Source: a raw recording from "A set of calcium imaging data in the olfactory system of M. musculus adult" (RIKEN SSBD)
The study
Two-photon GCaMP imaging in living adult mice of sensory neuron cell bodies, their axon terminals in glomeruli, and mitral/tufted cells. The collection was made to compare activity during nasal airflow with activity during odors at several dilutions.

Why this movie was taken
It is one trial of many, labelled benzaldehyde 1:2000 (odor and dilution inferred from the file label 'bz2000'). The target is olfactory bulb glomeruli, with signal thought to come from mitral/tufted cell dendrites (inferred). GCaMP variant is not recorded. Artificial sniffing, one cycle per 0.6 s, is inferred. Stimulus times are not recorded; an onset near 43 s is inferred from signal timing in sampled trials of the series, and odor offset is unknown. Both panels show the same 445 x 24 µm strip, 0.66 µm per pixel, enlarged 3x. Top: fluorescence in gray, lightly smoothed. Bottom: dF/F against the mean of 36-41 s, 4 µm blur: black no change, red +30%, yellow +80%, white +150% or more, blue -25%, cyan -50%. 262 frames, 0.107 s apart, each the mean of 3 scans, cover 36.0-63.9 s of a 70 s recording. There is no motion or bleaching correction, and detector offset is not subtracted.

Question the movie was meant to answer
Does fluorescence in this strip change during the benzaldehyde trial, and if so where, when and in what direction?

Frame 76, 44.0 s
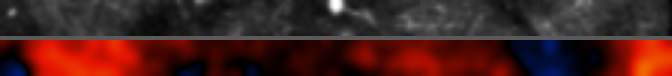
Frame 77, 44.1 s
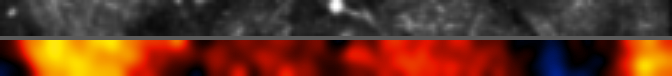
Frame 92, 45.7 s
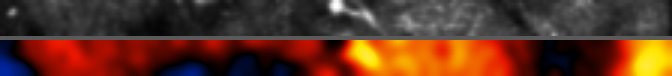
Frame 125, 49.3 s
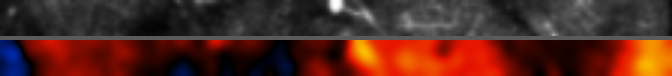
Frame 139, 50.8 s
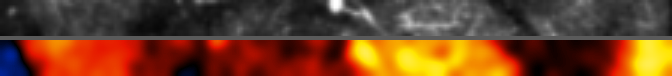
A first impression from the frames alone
One sub-domain of the brightest glomerulus shows both the deepest drop at odor onset and the largest rise at offset. Frames: at 44.0-44.8 s, while the neighbours surge, calcium in this glomerulus falls most clearly in the band along its near edge (about 10% by eye). From 56.2 s the same band rises first and most, to 50-60% at 57.5-58.2 s. At 58.2 s it stays high while the glomerulus interior is already weaker. The notes treat the near edge only as the place where the late rise is largest. Established: mitral/tufted cells can be suppressed during odor and fire after offset. Inference: the band may be the tuft or primary dendrite of one or a few sister cells that get stronger inhibition and rebound more strongly, so cells within one glomerulus would differ. A glomerular border is also where small axial movement gives paired false decreases and increases.

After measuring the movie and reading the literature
Odor-responsive band shows shared signal at higher gain
In one smell-processing module of one mouse's brain, a narrow band dips most when an odor starts and brightens most when it stops, but the same band also swings most before any stimulus, and that alone predicts most of the difference.

Untestable here: whether dip depth predicts rise size over repeats, whether the focus moved, and which cells are involved. There is 1 band in 1 glomerulus in 2 trials.

Most glomeruli in the strip brighten when benzaldehyde arrives near 44 s; the one with the brightest resting neuropil does not, and brightens only after the others fall, near 56 s. The observation that one oblique band in it changes most is real. The band falls 10.8% at onset against 1.5-2.7% elsewhere in the glomerulus, and reaches +52% after offset against 31-33%. The onset drop taken alone hardly exceeds the band's own earlier troughs (z -1.7), but airflow over the same strip makes the band dip 9.4% against 3.9% (z -6.3). The deeper dip is thus seen in 2 of 2 trials, the large rise in 1 of 2.

The proposed meaning, cells with selectively stronger inhibition and rebound, is not supported. Before any stimulus the same band already has the largest swings, in a pattern shared by both movies (r = 0.92), in phase with the interior within 12 ms. I measured that gain in one movie, fitted events in the other on 28 non-band tiles, and predicted the 8 band tiles. The odor rebound came out at 60.6% observed, 63.2% predicted, with 3 of 8 tiles above prediction; the airflow dip at -11.9% observed, -12.3% predicted, with 3 of 8 deeper. Higher gain alone accounts for these two events. Denser active dendrite as its reason is inferred; resting brightness is nearly equal.

Three results go against strict gain. The odor dip is 6.5% deeper than gain predicts (7 of 8 tiles); assumed stray light from the bright neighbours removes most of it (-1.1%, interval -5.1 to +2.7). Gain drifts between epochs: 2.02, 1.67, 1.80 in the odor trial and 1.82, 3.02, 2.38 in the airflow trial. The late airflow rise exceeds gain plus stray light by 3.4% (7 of 8 tiles) (all). Axial motion also stays open, since a small spot elsewhere fades by 20-24% during and after odor. Frame averaging limits timing but could not create a band that repeats between movies.

Diverse sister-cell responses and air-evoked suppression are in print; the nearest paper opened is PMC6597857, which concerns identified cells and timing. The probable source, Iwata et al. 2017, could not be read. What is left is a descriptive case and a caution: scale sub-domains by their ordinary pre-stimulus response before calling them different.

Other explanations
1. Distinct sister-cell tuft with selectively stronger inhibition and rebound: about 12%. For: items 1-3 under 'against' above. Against: the large odor rebound and the airflow dip are predicted by pre-stimulus gain, same sniff phase. A sister tuft with simply higher activity or expression is compatible with the gain account.
2. Neighbour scatter alone, lifting the edges and sparing the band: leaves 22% of the odor rebound and -4.5% of the airflow dip unexplained. Contributes to the odor dip; as sole cause about 3%.
3. Motion: about 6%. In-plane shifts here below about 0.5 px predict about 1% (method recovered a known shift). Axial motion is not excluded: texture correlation falls from 0.99 to 0.95-0.98, and a small left-hand spot drops 20-24% in the odor trial from 45 s on, though not during the onset dip, and changes +13 to -15% in the airflow trial.
4. Ordinary slow wander producing the onset drop of the odor trial: cannot be excluded for that trial (z -1.7); about 4% as the account of both trials.

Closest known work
Nearest, PMC6597857 (opened passages): two-photon, artificial inhalation in mouse; sister tufted cells of one glomerulus differ in timing, and suppression also occurs with clean air. Same: preparation type, within-glomerulus diversity, air-evoked suppression. Differs: identified somata and timing; here a neuropil band differs in gain with no resolved timing difference. What is left as new is only this descriptive case.
PMC5890244 (opened): sister mitral/tufted cells of the M72 glomerulus excited or inhibited by the same odor. Differs: spikes, awake, no neuropil map.
PMC11908152 (opened): suppressed mitral/tufted glomeruli beside excited ones. Differs: whole glomeruli; nothing sub-glomerular in passages read.
PMC3578271 (opened): OFF and INHIBITED juxtaglomerular cells near glomerular borders. Differs: cell bodies, other dyes.
PMC13116878 (opened): basal activity differs between glomeruli, not within.
PMC6265328 (abstract only): functional microdomains rare in OMP+/- and frequent in OMP-/- glomeruli. Differs: sensory axons, distinct odor responses.

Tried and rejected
In-plane motion: about 1% at most. ROI selection: unbiased masks agree. Low resting brightness inflating dF/F: F0 of band is 0.93-0.95 of interior; F0 does not predict relative rebound (r about 0). Earlier rise: unresolved. Slower decay: not different from adjacent interior. Unscaled comparison of absolute amplitude (rebound 1.96 times interior, pre-stimulus SD 1.33 times) looked like extra rebound, but SD is noise-diluted and the tile test removes the excess. Full-trace neighbour regression left a positive rebound residual of 6-16% and a dip residual of -3%; it was fitted mostly during odor, with slope 1.39 below the pre-odor 1.71, so it is not decisive. A first registration attempt failed on a software option.
Display processing: each frame is the mean of 3 scans, lightly smoothed, 8-bit, gamma 0.8; the detector offset is not subtracted. Averaging limits timing to 0.1 s and smoothing blurs band edges; neither could create a band that repeats in both movies at r = 0.92. An unsubtracted offset would dilute dF/F percentages. The excerpt ends at 63.9 s, so the airflow late rise is cut off.

